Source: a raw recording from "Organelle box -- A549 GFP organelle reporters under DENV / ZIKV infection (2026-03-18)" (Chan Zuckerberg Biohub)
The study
Live human A549 lung adenocarcinoma cells, each well carrying one GFP-tagged organelle marker, were imaged every 6 h under dengue infection, Zika infection or no infection (two control wells). The collection allows organelle reporters and label-free cell appearance to be compared across these conditions.

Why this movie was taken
It is one of 18 uninfected control fields with the RAB11A marker, from well B6; no virus was added. Left, GFP-tagged RAB11A, a marker for recycling endosomes, as the archive's maximum projection, which may not span the cells' whole depth. Right, one plane of label-free phase, reconstructed from brightfield, of the same field. Fluorescence is reduced in size and shown with gamma 0.7 and fixed contrast; the brightest parts can saturate. Scale 0.353 µm per pixel. Only 4 frames, at 0, 6, 12 and 18 h after the first frame, so cells can move, divide or detach unseen between them. No correction for bleaching, drift or focus was added. Machine-predicted nucleus and membrane channels are not shown. Fields of one well may overlap and are not independent replicates.

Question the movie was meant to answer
Without infection, what do the RAB11A signal and the cells' number, shape and arrangement look like over 18 h, and does anything change?

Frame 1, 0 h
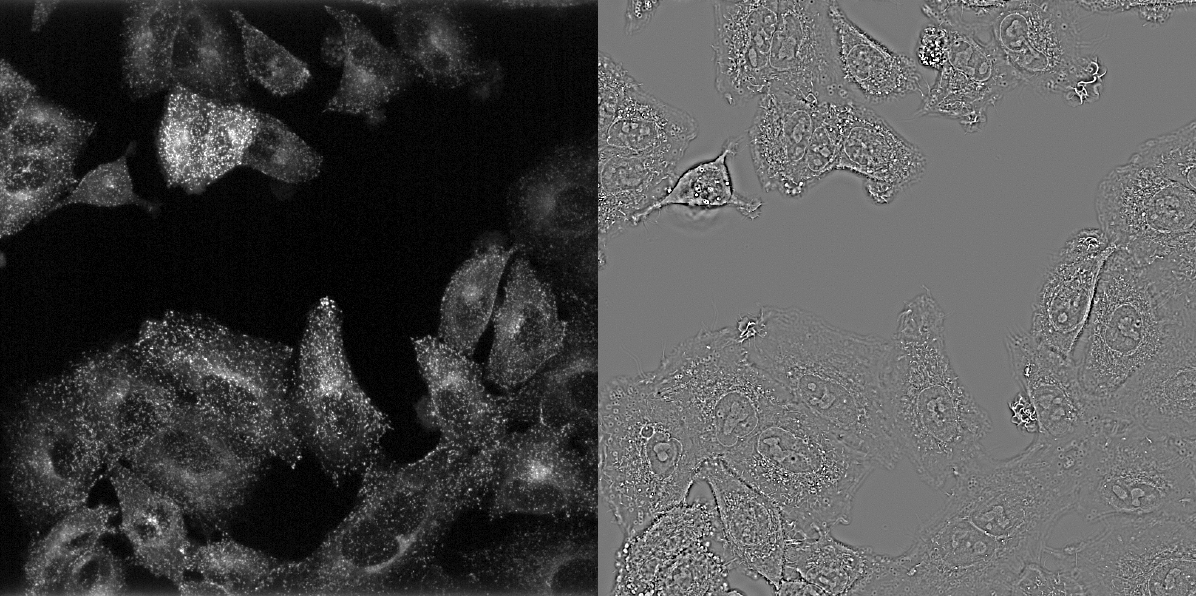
These A549 lung epithelial cells continually internalise surface membrane and return much of it. RAB11A, a small GTPase, works on the slower return route: in its GTP-bound form it recruits motors and tethers to recycling endosomes. In many cell types these vesicles cluster around the centrosome beside the nucleus and travel along microtubules to the cell surface, carrying cargo such as transferrin receptor and integrins. With no virus added, this field tests how much the compartment and the cells change through ordinary growth and movement.

At the start the cells form loose, flat islands around a large patch of open substrate, so they have room to spread and divide. Phase shows intact nuclei with distinct nucleoli. One small cell at the left is contracted, with thin processes, and is perhaps rounding up or migrating. RAB11A marks many separate puncta throughout the cytoplasm, while nuclei stay dim; several cells also have a denser juxtanuclear patch, consistent with a recycling compartment. In the tapered cell reaching into the gap, puncta also collect at the tip, suggesting recycling directed toward a protruding edge, although one frame cannot show vesicle or cell movement. The far brighter cells in the upper island probably express more reporter, so brightness alone does not measure recycling activity.

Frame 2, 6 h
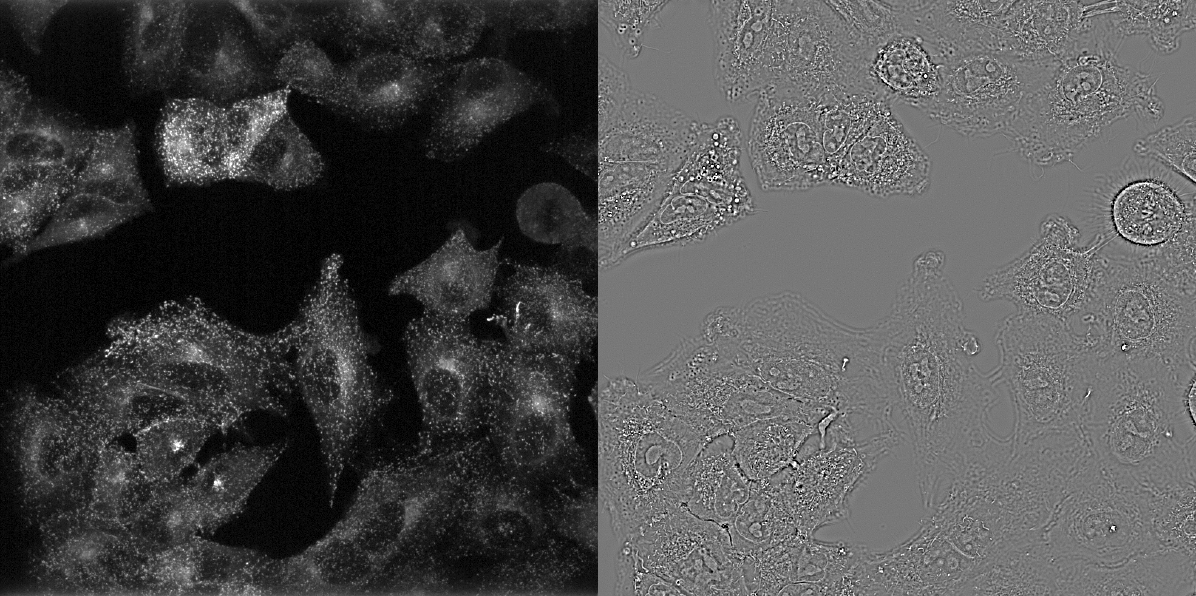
The cells are dividing as well as spreading, and open substrate falls from about 28% to 18% of the field. Near the right edge, where a flat cell lay before, a cell has rounded up, with fine retraction fibres still radiating to the substrate. A bar across its centre in phase excludes RAB11A, so this is probably a metaphase plate. The rest of its RAB11A is nearly uniform, without a juxtanuclear patch. The Rab11 effector FIP3 is likewise diffuse in metaphase and returns to the centrosome in anaphase (PMC3310825), although a round cell's thickness also blurs puncta.

Where the contracted cell stood, two cells lie against the island, with the same kind of refractile droplets. Their nuclei are side by side, RAB11A lines the border between them and each has a patch on its far side. They are probably its daughters, although a neighbour could have moved in. In the lower left, where one large nucleus lay, two smaller cells flank a narrow cleft, each with a compact RAB11A focus. They are probably sisters late in division, when Rab11 endosomes gather at centrosomes in other cells (PMC8933627).

The tapered cell's tip and nucleus have both advanced about 15 µm, so the whole cell has migrated. It has drawn out a thin trailing end, and its tip cluster is weaker, which gives little support to sustained delivery to the front.

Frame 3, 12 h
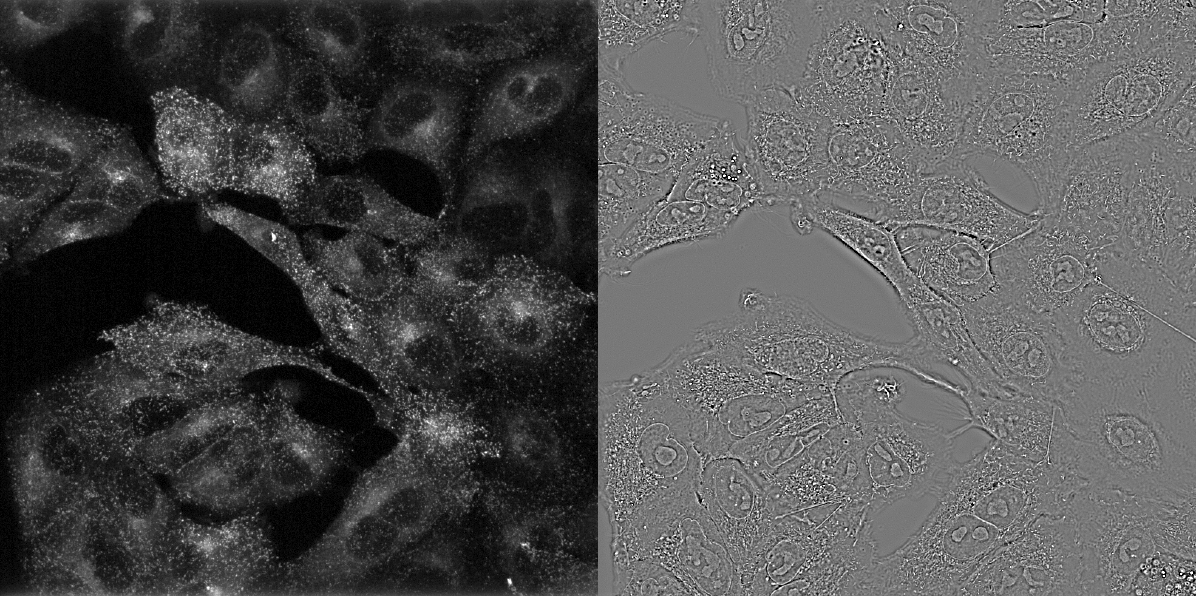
The cells have closed much of the gap between the islands, leaving about 8% of the field open, by migration and spreading together with division. Two slender cells now line the remaining open substrate and connect the right-hand sheet to the upper island. One may be the former tapered cell, but six hours is too long to trace it. Below them, a cell spans a smaller hole with a thin, concave-edged process, which suggests tension between adhesions at its ends.

The rounded cell is gone. Two flat cells with neighbouring nuclei occupy its area, and both are as dim in RAB11A as the flat cell that first lay there, so they are probably its respread daughters. Replacement by neighbours remains possible.

The lower-left pair has flattened too. Two nuclei now lie pressed together with a line of RAB11A along the border between them, and the compact foci have loosened into broad juxtanuclear patches, as expected if sister cells return to interphase. The droplet-bearing pair at the left remains together; its upper cell has a brighter juxtanuclear RAB11A cluster than before.

RAB11A still marks dispersed puncta and juxtanuclear patches in many cells, so the recycling compartment persists through this rearrangement. Puncta line the slender cells without a clear tip cluster, so these cells show no front-directed accumulation.

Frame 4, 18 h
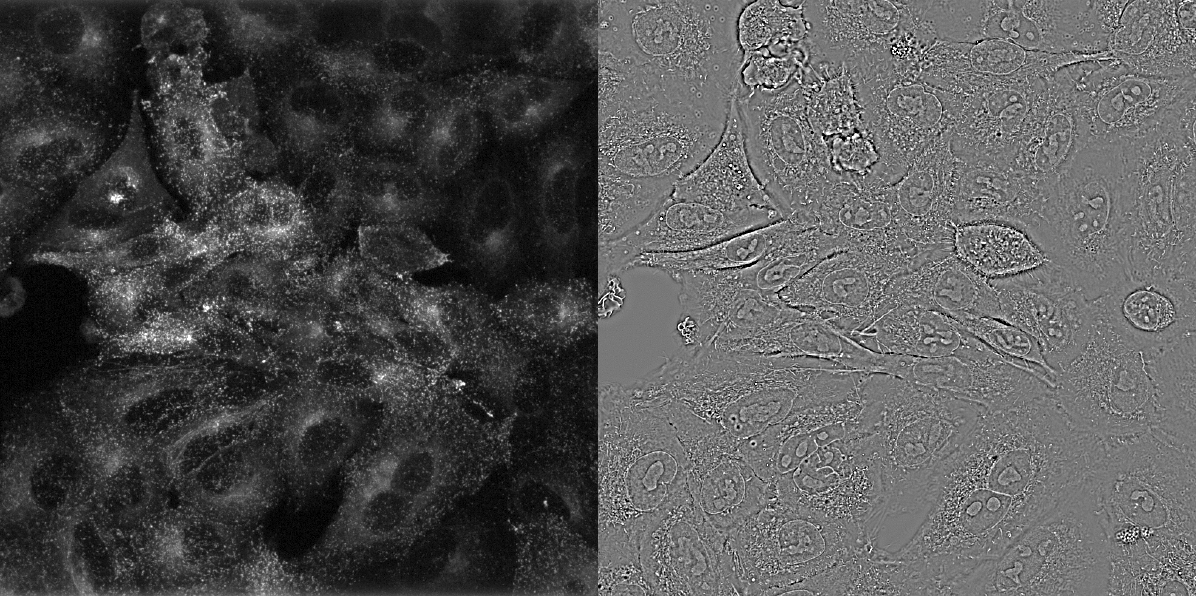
The cells have nearly covered the open substrate. Spreading and migration probably did most of this last closure, since about as many nuclei can be counted as at 12 h. Slender cells lie roughly parallel across the former gap, as crowded neighbours often do when they align. Open substrate remains mainly at the left edge, with a smaller gap lower down.

The recycling compartment persists: RAB11A still marks scattered puncta and juxtanuclear patches. The probable daughters near the right edge each have their own RAB11A-poor nucleus and juxtanuclear patch. A triangular cell at upper left now holds a very bright RAB11A cluster. Its refractile droplets suggest it belongs to the left-hand pair, whose upper cell already had a brighter cluster at 12 h. The cluster has therefore probably built up in one cell, as packed pericentrosomal endosomes or a reporter aggregate. Fine streaks in the lower cells could be tubules, vesicles aligned on cytoskeleton, or overlapping cell edges. The brighter centre probably reflects high-expressing cells moving in and overlapping, rather than increased recycling.

Several rough, blebbed masses in the upper island are probably dying or detaching cells; the topmost still has RAB11A puncta. A compact spindle-shaped cell has retraction fibres at its margin, no visible nucleus and RAB11A concentrated at its ends, so it may be rounding for mitosis. Even without virus, then, confluence, division, shape change and apparent cell loss form part of the baseline.

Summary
RAB11A recruits motors and tethers to recycling endosomes, which return internalised membrane and receptors to the cell surface. At 0 h these A549 cells formed loose islands, with RAB11A in dispersed puncta, denser juxtanuclear patches in some cells and a cluster at the tip of one tapered cell. By 6 h the tapered cell had migrated about 15 µm and its tip cluster had weakened. A rounded cell near the right edge, with retraction fibres, a probable metaphase plate and nearly uniform RAB11A, was very probably in mitosis. Two probable sister pairs had also appeared, one in place of the contracted cell at left and one at lower left with compact RAB11A foci. By 12 h two flat, dim cells occupied the rounded cell's place, the lower-left foci had loosened, and slender cells bridged much of the gap. By 18 h the layer was nearly confluent and central cells lay roughly parallel. Several rough masses in the upper island probably were dying or detaching cells. Puncta and juxtanuclear patches were present in every frame, so the compartment persisted while cells divided, moved and changed contacts.

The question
The movie answers in part. Without infection, RAB11A keeps its basic pattern of puncta and juxtanuclear patches in all four frames, although brightness and clustering vary greatly between cells. Mean RAB11A signal over cell-covered area stays within about 15%. Resolved puncta per area fall by about a fifth, but not in two other uninfected fields, so this is probably a change in which cells fill the field and how they overlap. Cell arrangement clearly changes: open substrate falls from about 28% of the field to 18%, 8% and 2%, and many central cells become slender and aligned. A rough hand count of nuclei rises from about 30 to 45. Division probably contributes, but its share cannot be separated from entry across the borders and loss. Six-hour gaps prevent tracking vesicles and most cells. Saturation, unequal expression and overlap prevent brightness from measuring recycling, and one field cannot represent the well.

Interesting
1. RAB11A seems to follow the cell cycle: diffuse in the rounded cell, compact in each of the two lower-left cells at 6 h, then looser by 12 h beside two nuclei with RAB11A along their shared border. Another uninfected field shows a similar contracted pair with foci that loosen within 6 h. Sisterhood is likely, not traced. Frequent imaging with a centrosome marker and transferrin recycling would test whether recycling pauses and restarts.

2. Two closely apposed nuclei recur in the lower centre in all four frames. Unlike the probable sister pairs, no RAB11A line separates them, and at 12 and 18 h they share one RAB11A patch. This favours one binucleate cell, perhaps after failed cytokinesis, but a thin border could be missed. Disrupting Rab11 endosomes impairs abscission and leaves cells prone to binucleation elsewhere (PMC8933627), so membrane staining and comparison with untagged cells would be useful.

3. Unusually bright RAB11A structures appear at single times: elongated in a right-hand cell at 6 h (about 8 µm), crescent-shaped over a slender cell's nucleus at 12 h. A cluster in the left-hand droplet-bearing cell instead seems to brighten from 6 to 18 h. They might be tubular endosomes, packed vesicles, reporter aggregates or debris; confidence is low. Fast volumetric imaging with a second recycling marker and endogenous RAB11A staining could distinguish these.

